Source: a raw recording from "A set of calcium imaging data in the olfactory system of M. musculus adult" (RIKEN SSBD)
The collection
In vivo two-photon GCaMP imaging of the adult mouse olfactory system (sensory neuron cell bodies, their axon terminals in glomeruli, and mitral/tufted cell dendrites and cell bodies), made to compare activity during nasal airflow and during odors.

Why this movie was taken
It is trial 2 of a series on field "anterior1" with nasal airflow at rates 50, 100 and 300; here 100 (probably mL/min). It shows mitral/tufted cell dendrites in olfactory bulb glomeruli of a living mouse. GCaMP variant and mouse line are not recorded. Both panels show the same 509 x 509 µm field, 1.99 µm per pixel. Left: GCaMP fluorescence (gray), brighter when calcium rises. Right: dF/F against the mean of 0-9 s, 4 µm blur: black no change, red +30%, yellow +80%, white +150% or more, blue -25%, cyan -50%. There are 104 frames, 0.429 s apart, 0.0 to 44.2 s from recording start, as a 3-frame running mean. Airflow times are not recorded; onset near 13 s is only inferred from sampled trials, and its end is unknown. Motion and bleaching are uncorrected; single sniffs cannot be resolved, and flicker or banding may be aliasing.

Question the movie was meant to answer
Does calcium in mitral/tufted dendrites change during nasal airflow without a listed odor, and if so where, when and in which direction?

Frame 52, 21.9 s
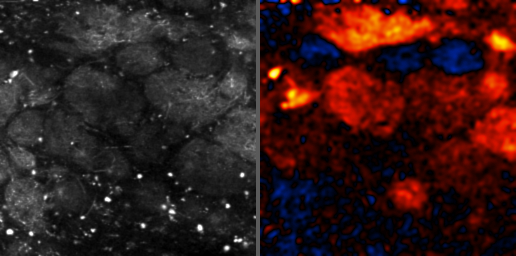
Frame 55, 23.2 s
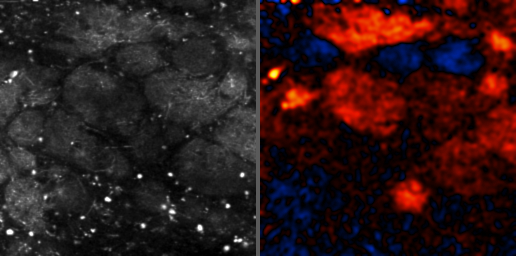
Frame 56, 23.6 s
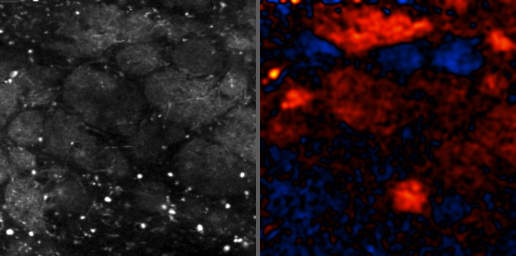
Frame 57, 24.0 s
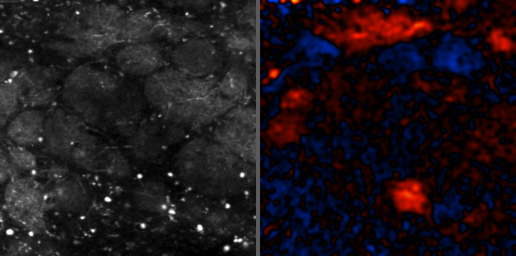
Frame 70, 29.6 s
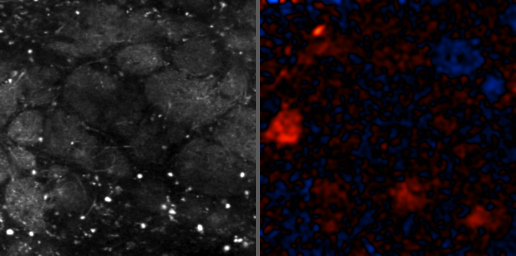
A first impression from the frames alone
A nearly spared glomerulus turns on about 7 s late and fluctuates long after the drive ends. The tufts are close to flat at 13.7 s, creep up from about 20.6 s to 8% by 24 s, reach 18% near 29 s, then rebound twice (15% at 33.9 s, 13% at 38.6 s). A rise during ongoing drive, before the collapse, cannot be explained by offset rebound alone. Rebounds 10-14 s after the collapse cannot be slow GCaMP clearance alone. Waning inhibition, slow recruitment of external tufted cells, delayed odorant or state-dependent input remain possible. According to the notes every other trial opened shows a late rise.

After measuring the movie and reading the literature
One glomerulus brightens as the air stops
In the mouse smell centre, one small input unit that stays nearly quiet through most of an air puff to the nose became active around the apparent end of the puff in all six trials measured, peaked about 3 to 6 seconds later, and faded unevenly over the following 10 to 20 seconds.

What this report cannot settle comes first. No trial varies airflow duration, none lacks airflow, and there is no stop time, sniff trace or sensory-axon recording. Cause is therefore untested.

What is seen: most glomeruli brighten within a second of the inferred onset, and the drive collapses near 23-24 s. One round glomerulus at the left edge stays near baseline at 17-20.5 s and then rises in 6 of 6 trials, to 20-29% at rates 50 and 100 and 51% in the single rate-300 trial. Its largest pre-stimulus 5-s means are 1.3-3.7%. In the main movie it peaks at 29.2 s, rebounds at 33.9 and 38.6 s, and falls to about 6% by 42-44 s. Rebounds occur in 5 of 6 trials, at different times. Its +11% at onset may be scattered light, because about 0.3 of the nearby gap signal accounts for it, but that factor was fitted to the onset.

Could processing make it? The 3-frame mean can move an event 0.43 s earlier, not create a 10-s rise. The display gamma changes amplitude only, no ROI pixel was saturated, and adjacent tissue does not rise. Split halves agree. Slow focus change is unlikely but was not tested in depth.

The first reader held that the rise begins during drive, so offset rebound alone cannot explain it. My first draft dismissed this too strongly. At 21.9-22.3 s only 2 of 6 trials exceed the baseline range, not this movie; 6 of 75 quiet tiles creep as much. By 22.7-23.2 s, 4 of 6 do, including this movie. The clock is uncertain: the top glomerulus falls fastest at 24.2 s in 5 of 6, other regions often earlier. On the other side, half-peak follows at 24.5-26.2 s in all six, and 3 of 6 trials step exactly at the collapse. The other 3, including this movie, rise fastest 1-4 s after it. At rate 50 most of the field had quieted before 20 s, yet this glomerulus waited.

I favour an airflow-OFF response at about 50%, with late recruitment or waning inhibition during flow close behind at about 33%. A patch near (221,218) also rises late, but it was already active during flow at rate 100, so I claim one glomerulus only.

The nearest known result I opened is OFF responses to odor in juxtaglomerular neurons, established by varying duration. Mitral/tufted cells also signal odor decrements, and sniff bursts can mimic offset responses. What is left as new is the mitral/tufted tuft, the lack of a listed odor, and the long after-activity, in one field. The probable source paper was not readable and may plot it. The decisive experiment is several airflow durations with sensory axons imaged in the same glomerulus.

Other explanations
1. Late recruitment or waning inhibition during flow, with or without a boost at its end (the first reader's reading): about 33%. For: 4 of 6 exceed the null at 22.7-23.2 s; pooled early creep p=0.006. Against: 100_1 starts only at the collapse and 300_2 nearly so; at 21.9-22.3 s only 2 of 6 exceed it and the t-test is p=0.08. The 3-frame mean moves events up to 0.43 s earlier, and stop time is inferred.
2. Delayed odorant, humidity or changed breathing around the stop: about 13%. For: PMC3610170 describes apparent offset responses from sniff bursts; no sniff trace. Against: only 6 of 240 tiles, all on or beside this glomerulus or the patch near (221,218), meet the late-rise criterion in 4 or more trials.
3. Spontaneous activity: about 2%; 6 of 6 exceed the pre-stimulus maximum.
4. Drift, focus, indicator decay, crosstalk: about 2%. Focus was not tested by a z-stack.
Percentages are judgements.

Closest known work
Nearest: PMC3578271 (passages opened): OFF calcium responses to odor offset in juxtaglomerular neurons, proven by varying duration. Same: rise at stimulus end. Differs: interneuron bodies, odor. Left as new: mitral/tufted tufts of one glomerulus, airflow without a listed odor, 6 trials, after-activity lasting 10-20 s.
PMC6397952 (passages opened): mitral/tufted cells signalling odor decrements. Differs: spikes, odor steps, single-sniff scale.
PMC8059884 (passages opened): slow rises and slow returns of glutamate on M/T dendrites; suppression mostly mirrored in input. Differs: odors.
PMC3610170 (passages opened): apparent offset responses explained by sniff bursts.
PMC13116878 (passages opened): summarises Iwata 2017 airflow responses (about 50% of axon, 80% of mitral-dendrite glomeruli); no OFF response in the passages read.
PMC11908152 (passages opened): methods only, nothing relevant.

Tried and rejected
Second OFF glomerulus at (221,218), claimed in my draft: narrowed. It is high late in 6 of 6, but already up 5-13% during flow in all 4 rate-100 trials; its tiles pass in only 4 and 3 of 6. 
(66,197): late -0.6 to 12%, below 10% in 5 of 6; it rises above its null in 5 of 6 but was not accepted as a clear case.
(146,195): remains 26-74% late, but it is a decaying response in rate-50/100 trials, so after-activity is not unique to this glomerulus.
Bright-spot focus check: inconclusive; some spots are saturated and one beside the glomerulus rises about 8% late in 100_1.
Cluster crosstalk: late correlation -0.12 in the main movie but -0.52 and -0.63 in 100_1 and 100_3; a direct spill would be positive. This opposition is unexplained.
Piecewise fits start at 20.6-22.5 s; they may be biased early by a slow-then-fast shape, but they agree with an early start.
Creep as general drift: 75 quiet tiles average 0.03% (SD 1.9); 6 of 75 reach this glomerulus's 3.1%, so that early creep alone is not exceptional.

